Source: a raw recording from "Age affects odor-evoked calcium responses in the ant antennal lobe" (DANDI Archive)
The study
The authors image odour-evoked calcium in the antennal lobe of living clonal raider ants (Ooceraea biroi, clonal line B) to ask whether odour coding differs between young, nurse-like ants (about two weeks old) and older, forager-like ants (about two months old). Ants received five general odorants, two alarm pheromones or paraffin oil solvent; odours were used at 3% or 48%.

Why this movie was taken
It is one of many trials, not chosen for its content. A 61-day-old worker received 3% isopropanol, a general odorant, triggered from 2.4 to 7.4 s. GCaMP6s (brighter when calcium rises) is in Orco-positive olfactory sensory axons in the glomeruli. Right antennal lobe; up is lateral, right is anterior, though the picture may be rotated or mirrored. Top row: mean of 4 planes 25-70 µm deep; bottom: 4 planes 85-130 µm deep; glomeruli outside these are missed. Left: fluorescence, contrast set per row. Right: dF/F against the first 3 volumes (dark grey no change, brighter a rise, black a fall). 40 volumes, 1.21 s apart, 0-47.18 s; 0.385 µm per pixel. Planes were aligned in x and y only; depth motion can cause flicker or bright-dark mottling, and bleaching can cause slow dimming.

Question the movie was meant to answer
Does glomerular calcium change around the isopropanol stimulus in this older ant, and if so where and when?

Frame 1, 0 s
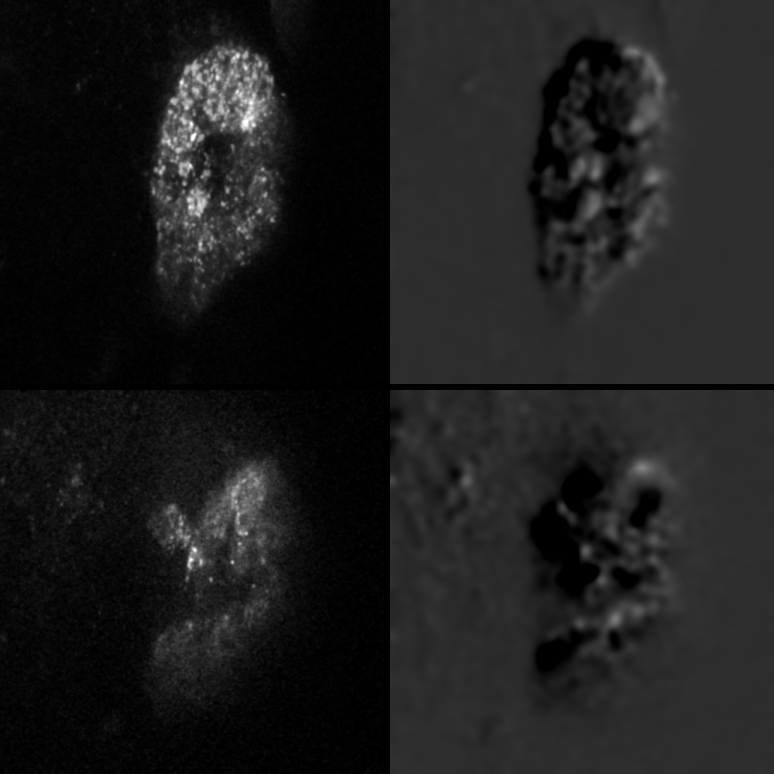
The olfactory sensory neurons are resting before any odour arrives, and their axon terminals glow with baseline GCaMP6s. Each neuron's cell body lies in the antenna, and its axon runs to the antennal lobe. In insects generally, neurons sharing a receptor converge on the same glomerulus, where they synapse onto projection neurons and local interneurons. Clonal raider ants have roughly 500 glomeruli, an expansion linked to their large odorant receptor family. When an odorant opens receptor-Orco channels, spikes reach the terminals, calcium enters through voltage-gated channels and transmitter is released, so GCaMP6s should brighten in whichever glomeruli are tuned to isopropanol.

Here the superficial planes show a dense, granular mass of labelled terminals around a darker, sparsely labelled core. Deeper planes show fewer, dimmer glomerular clusters, partly because light scatters in tissue. Resting brightness reflects indicator amount and axon density as well as calcium, so brighter glomeruli are not necessarily more active.

The dF/F already shows strong dark patches beside bright rims, before stimulation and within the baseline window itself. This paired pattern along lobe edges suggests the brain shifted between the first volumes, rather than axons falling silent. A real odour response should instead fill discrete glomeruli after 2.4 s.

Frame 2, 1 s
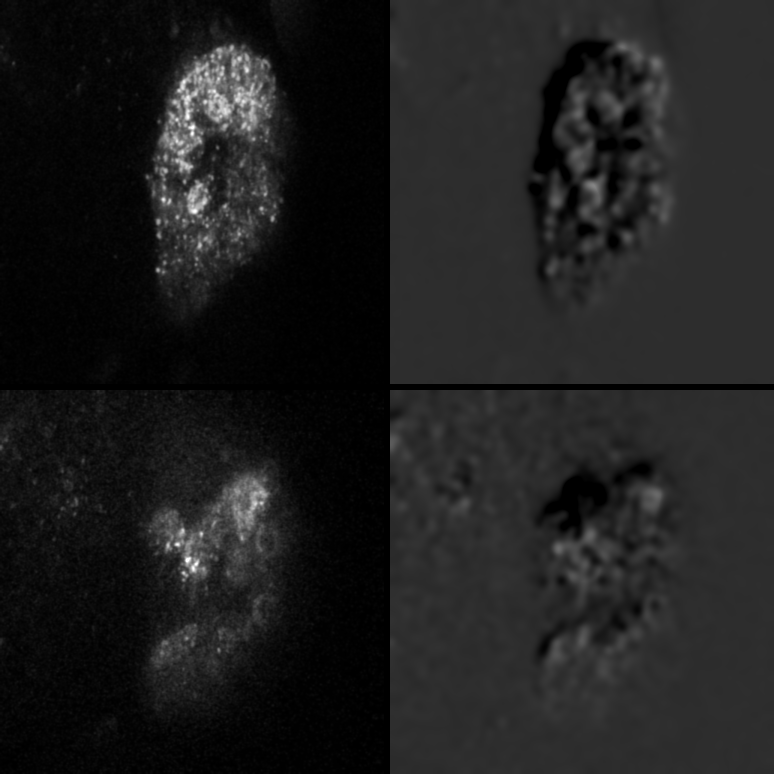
The sensory neurons are still waiting for odour, and what changes over this second is mainly which part of the lobe sits in focus. In the superficial planes, two rounded glomeruli now stand out, one in the dense terminal mass and one beside the dark core. In the deeper planes, faint ring-shaped profiles appear along one side while the central cluster looks brighter. Rings are what axons ending mainly in a glomerulus's outer shell would produce in cross-section; honeybee sensory axons end this way, so these ant axons may too.

The dF/F pattern rearranges within one volume, with dark patches shrinking or moving and neighbouring areas turning mottled. Spontaneous firing could contribute, but simultaneous changes in outline and texture at both depths fit brain movement better, probably from muscle contraction or haemolymph pumping. Because these volumes form the baseline, an odour response must exceed this pre-stimulus fluctuation and persist in the same glomerulus.

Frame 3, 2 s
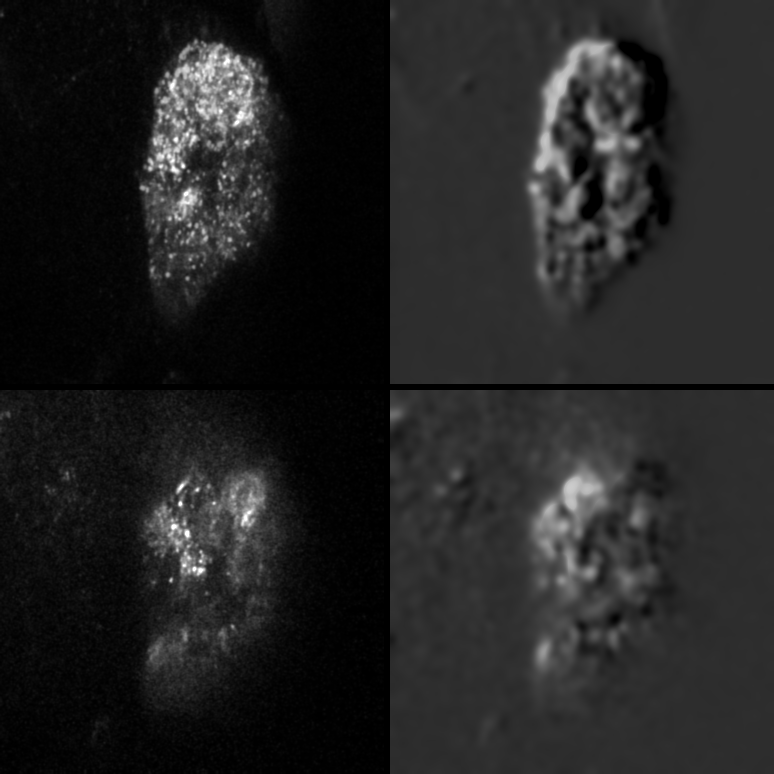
The sensory axons show no recognisable odour response yet; the whole antennal lobe has moved again, just as the odour is triggered. In the superficial planes its outline slides sideways, so one long edge turns bright in dF/F while the opposite edge goes dark, reversing the previous second's pattern. Calcium entry would brighten glomeruli tuned to isopropanol, not one flank of the lobe. The rounded glomerulus in the dense mass blurs into its neighbours, and in the deeper planes an arc of bright puncta appears where tissue was dark. Different terminals have probably moved into focus, so depth motion is likely too.

The reversal is partly arithmetic: this volume belongs to the baseline, and the three baseline volumes must average to about zero. Odour also needs time to reach the antenna, so little calcium rise is expected yet, though any early response here would slightly raise the baseline and be underestimated.

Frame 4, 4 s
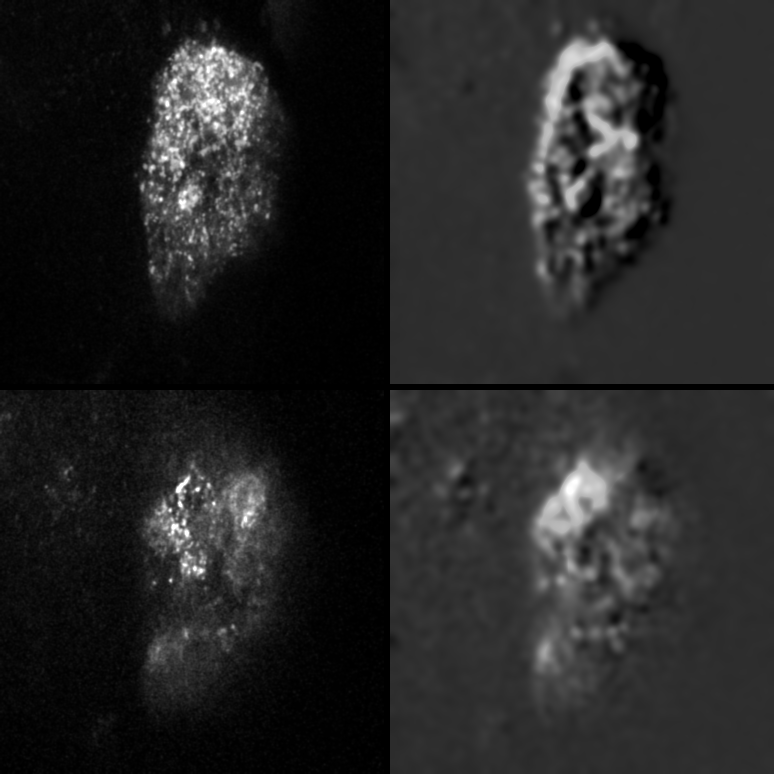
The first volume well inside the odour pulse shows no clear isopropanol response, though one deep cluster becomes a candidate. There, dF/F strengthens and spreads from a small patch into two adjoining, partly ring-like profiles, perhaps neighbouring glomeruli. About a second of odour is long enough for receptor-Orco currents to drive spikes and calcium entry, and GCaMP6s, with its slow decay, would accumulate that signal.

However, the same cluster was already bright at odour onset, and in raw fluorescence its puncta rearrange, with the arc condensing into a short streak. Terminals moving into focus could therefore produce much of the gain.

In the superficial planes, one flank stays bright and the opposite flank dark, so the lobe probably remains displaced from its baseline position. The new branching bright ridge is narrow, more like shifted glomerular borders than filled glomeruli. Calcium in the deep cluster should decline after odour ends; a displacement need not.

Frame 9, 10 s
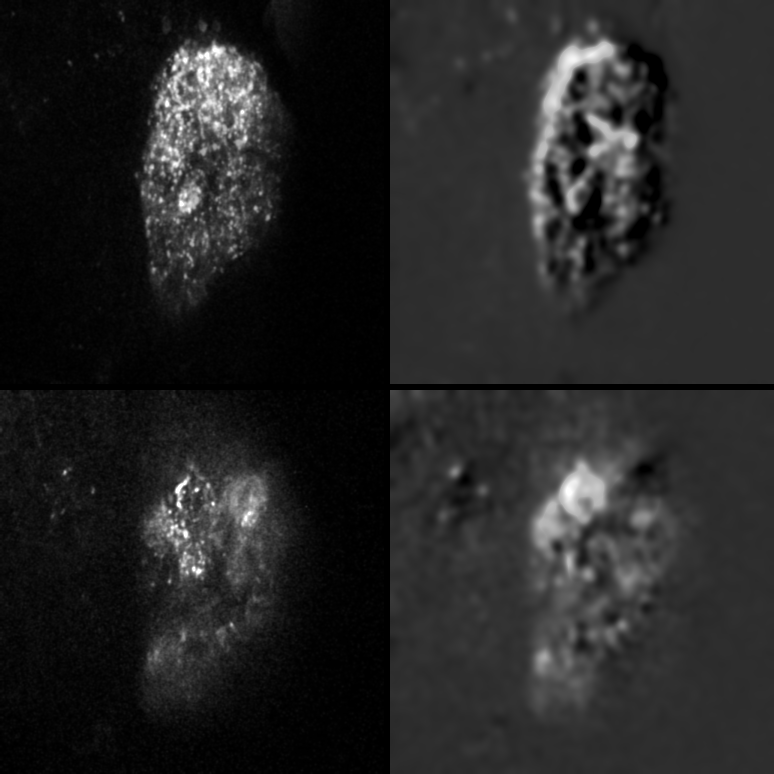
The sensory axons show no clear isopropanol response across the odour pulse and the first two seconds or so after it. Terminals driven by odour should accumulate calcium while receptor-Orco channels are activated, then lose it as firing stops and calcium is pumped out. Instead, the candidate deep cluster is already bright early in the pulse, weakens and recovers while odour is still on, and its larger profile stays bright at 10 s. Only the adjoining profile looks somewhat narrower and dimmer, within the fluctuation seen during the pulse.

The superficial branching ridge and bright and dark flanks also persist almost unchanged, so the lobe has probably settled in a new position after moving during baseline. In the deep planes the bright streak persists as a curved hook, fitting terminals that stayed in focus.

The signal that best follows the odour's timing lies outside the glomeruli: a faint haze in tissue beside the lobe is brightest at 5 s and about a sixth weaker by 10 s. It was already climbing before odour and fills no glomerulus, so scattered light or movement could produce it, and it is not evidence that the axons responded. Slow odour clearance and GCaMP6s decay could still hide a small response; later volumes will test whether the cluster fades independently of the displacement pattern.

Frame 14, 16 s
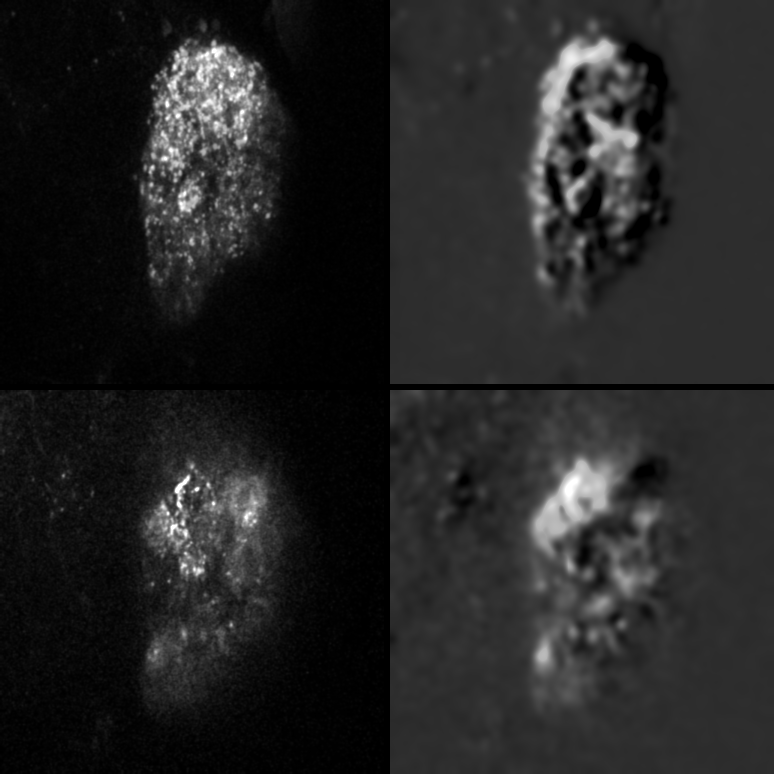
The sensory axons still give no recognisable isopropanol response, and the deep candidate cluster shows no fading at all since the odour ended more than eight seconds ago. Its larger profile stays bright, and the adjoining one, which had looked dimmer at 10 s, has filled in again so the two form an almost continuous band, strongest around 13 s. Persistence alone would not exclude odour: in another recording of this ant, a deep glomerulus that brightened during 3% 3-hexanone was still about twice its baseline at this time, though already past its peak. The cluster here has instead grown slightly brighter since 10 s.

A lasting shift in focus explains this more simply: the bright hook of terminals stays in the deep planes with only small changes of shape, while the superficial ridge and the bright and dark flanks hold their pattern. Small puncta outside the lobe also lose their bright spots, as slight further movement would produce. Lingering odour or prolonged firing in these axons remains possible, but neither would readily explain brightness already present at odour onset.

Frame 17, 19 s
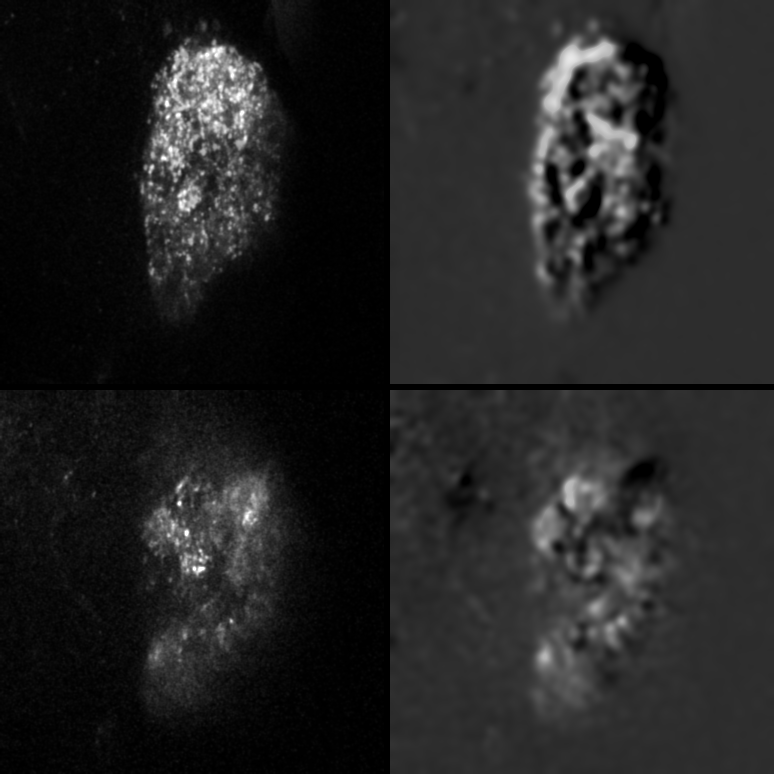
The deep candidate cluster finally dims, but too abruptly to look like recovery from isopropanol. It grew slightly brighter up to 17 to 18 s, then drops within a single volume to two separate, weakly bright profiles, about twelve seconds after the pulse. Axons that stop firing can lose calcium quickly, but GCaMP6s usually trails off gradually: in another recording of this ant, the deep glomerulus that brightened during 3-hexanone faded over tens of seconds without any such step.

Raw fluorescence points to movement: the hook of terminals breaks into scattered puncta while a small group nearer the lobe's middle sharpens. The ring-like profile on the opposite side also loses its outline, and puncta outside the lobe change. The deep tissue has therefore probably shifted in depth again, carrying the hook out of focus. The superficial ridge and flanks barely change, so the movement may have been greater at depth or fallen while deep planes were being scanned. A sudden stop in spontaneous firing remains possible, but would not explain the wider rearrangement.

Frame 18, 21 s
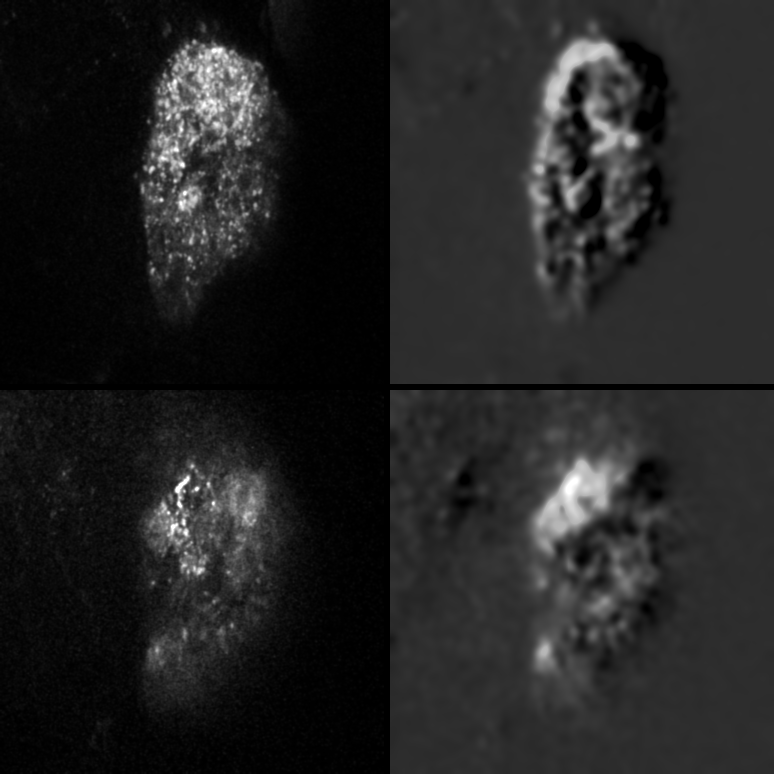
The deep candidate cluster brightens again within about one volume, more than thirteen seconds after the isopropanol pulse, so its dimming at 19 s was a brief interruption, not the end of a response. The two weakly bright profiles merge back into a broad band, and in raw fluorescence the hook of terminals reappears in much the same place and shape. Spikes can raise terminal calcium this quickly, but they would not restore the outline of a structure that had broken into scattered puncta. The deep tissue has more likely slipped out of focus and returned, perhaps through a muscle twitch.

The rest of the deep lobe fits this: as the cluster brightens, patches toward its middle and opposite side darken or break up. Superficial terminals also shift slightly, with the branching ridge narrowing and bending, while the flanks keep their pattern. A spontaneous burst in the cluster's axons could add to the gain, but this trial still offers no clear odour response.

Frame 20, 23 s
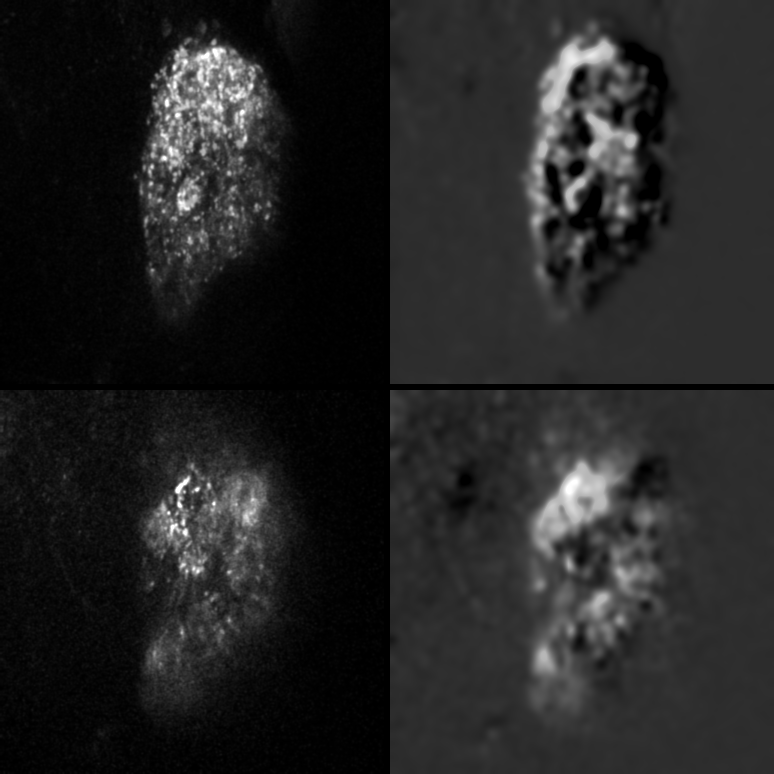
The sensory axons show no new odour-locked activity more than fifteen seconds after the isopropanol pulse; the lobe's surface has simply slid back into the focus it held before 21 s. In the superficial planes, the rounded glomerulus beside the dark core goes from a compact clump of puncta back to the oval with a dimmer centre seen at 17 to 18 s, and labelled terminals again fill in part of the core. The branching ridge broadens back into a patch. A section moving through a glomerulus whose axons end mainly in its outer shell would change in this way, which modestly supports the earlier shell idea.

The deep hook left focus at 19 s and the superficial pattern at 21 s, and each was restored one volume later. A single brief movement, straddling the scan of two volumes, would probably do this.

In the deep planes, the candidate cluster and its hook now hold steady, while patches toward the opposite end of the lobe regain the brightness they had at 18 s. Weak spontaneous firing could contribute there, but the return of the same anatomy at both levels favours movement.

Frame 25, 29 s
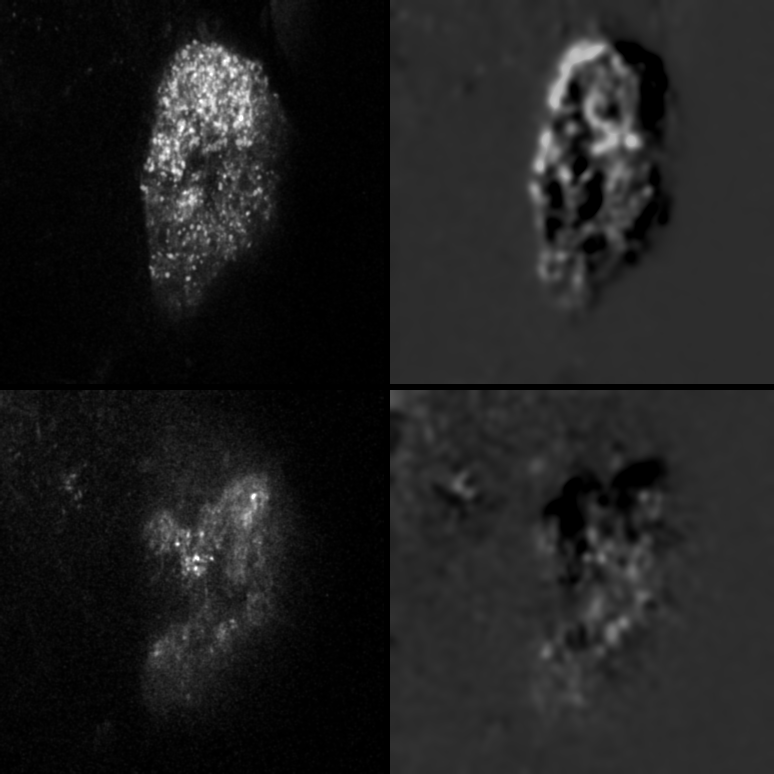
The lobe holds nearly still for about five seconds, then lurches within one volume, more than twenty-one seconds after isopropanol ended, probably because a muscle contraction or gut movement shifted the brain in depth. Through 28 s the deep candidate cluster keeps its strong dF/F; at 29 s its hook of terminals vanishes, leaving a dark notch in the lobe, and dF/F there falls below baseline. Axons falling silent could lower GCaMP6s, but would not be expected to erase labelled structure this fast while terminals nearby remain sharp.

The superficial planes change in the same volume: the oval glomerulus loses its outline, the dark core reopens and the branching ridge becomes a curved band. Puncta outside the lobe also reappear. The bright and dark flanks persist, so the lobe has not simply returned to its baseline position. The cluster's brightness therefore mostly tracked focus, making the 4 s candidate a poor one for an odour response.

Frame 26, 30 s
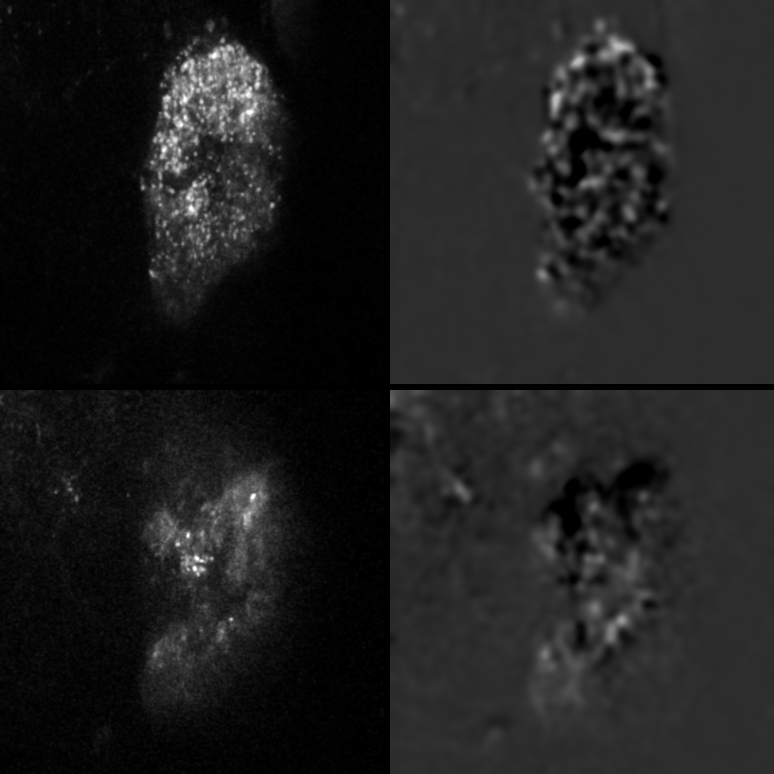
The lobe's surface now slides back sideways toward its baseline position, continuing a movement that reached the deep tissue in the previous volume. The bright and dark flanks, present since the odour pulse, largely collapse within this one volume, confirming that they recorded displacement rather than sustained firing or silencing of axons. Raw fluorescence shows the rounded end of the lobe shifting across and the sparsely labelled core opening wider.

The match to baseline is imperfect: fine mottling replaces the curved band, as individual terminals no longer overlie their baseline positions, and probably lie at a slightly different depth. Neighbouring spots of opposite sign, finer than whole glomeruli, do not resemble a tuned response.

The deep terminals change little. The hook stays missing and the former candidate cluster stays mostly below baseline, although a patch at the opposite end brightens weakly. Sensory axons still show no recognisable isopropanol response, but a small one could be hidden by this movement.

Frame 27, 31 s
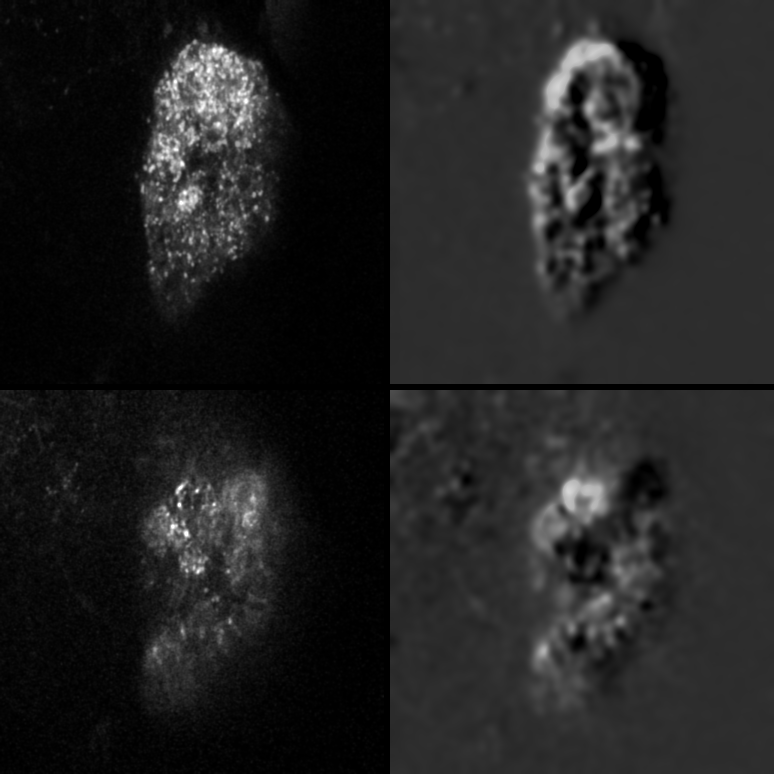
The lobe springs back within one volume toward the displaced position it held from the odour pulse until 28 s, so the return toward baseline at 30 s was part of a brief excursion. A muscle twitch followed by elastic recoil of the brain would probably do this. In the superficial planes the bright and dark flanks reappear, and the rounded glomerulus beside the core regains its outline.

At depth, a ring of labelled terminals now fills the notch left when the hook vanished, and its dF/F flips from below baseline to strongly bright. The hook was probably part of this glomerulus's rim, and the hollow profile again fits axons ending mainly in the outer shell. Spikes could brighten terminals this fast, but the concurrent superficial shift and the fading of puncta outside the lobe favour refocusing. About 24 s after the pulse, this is not a credible isopropanol response.

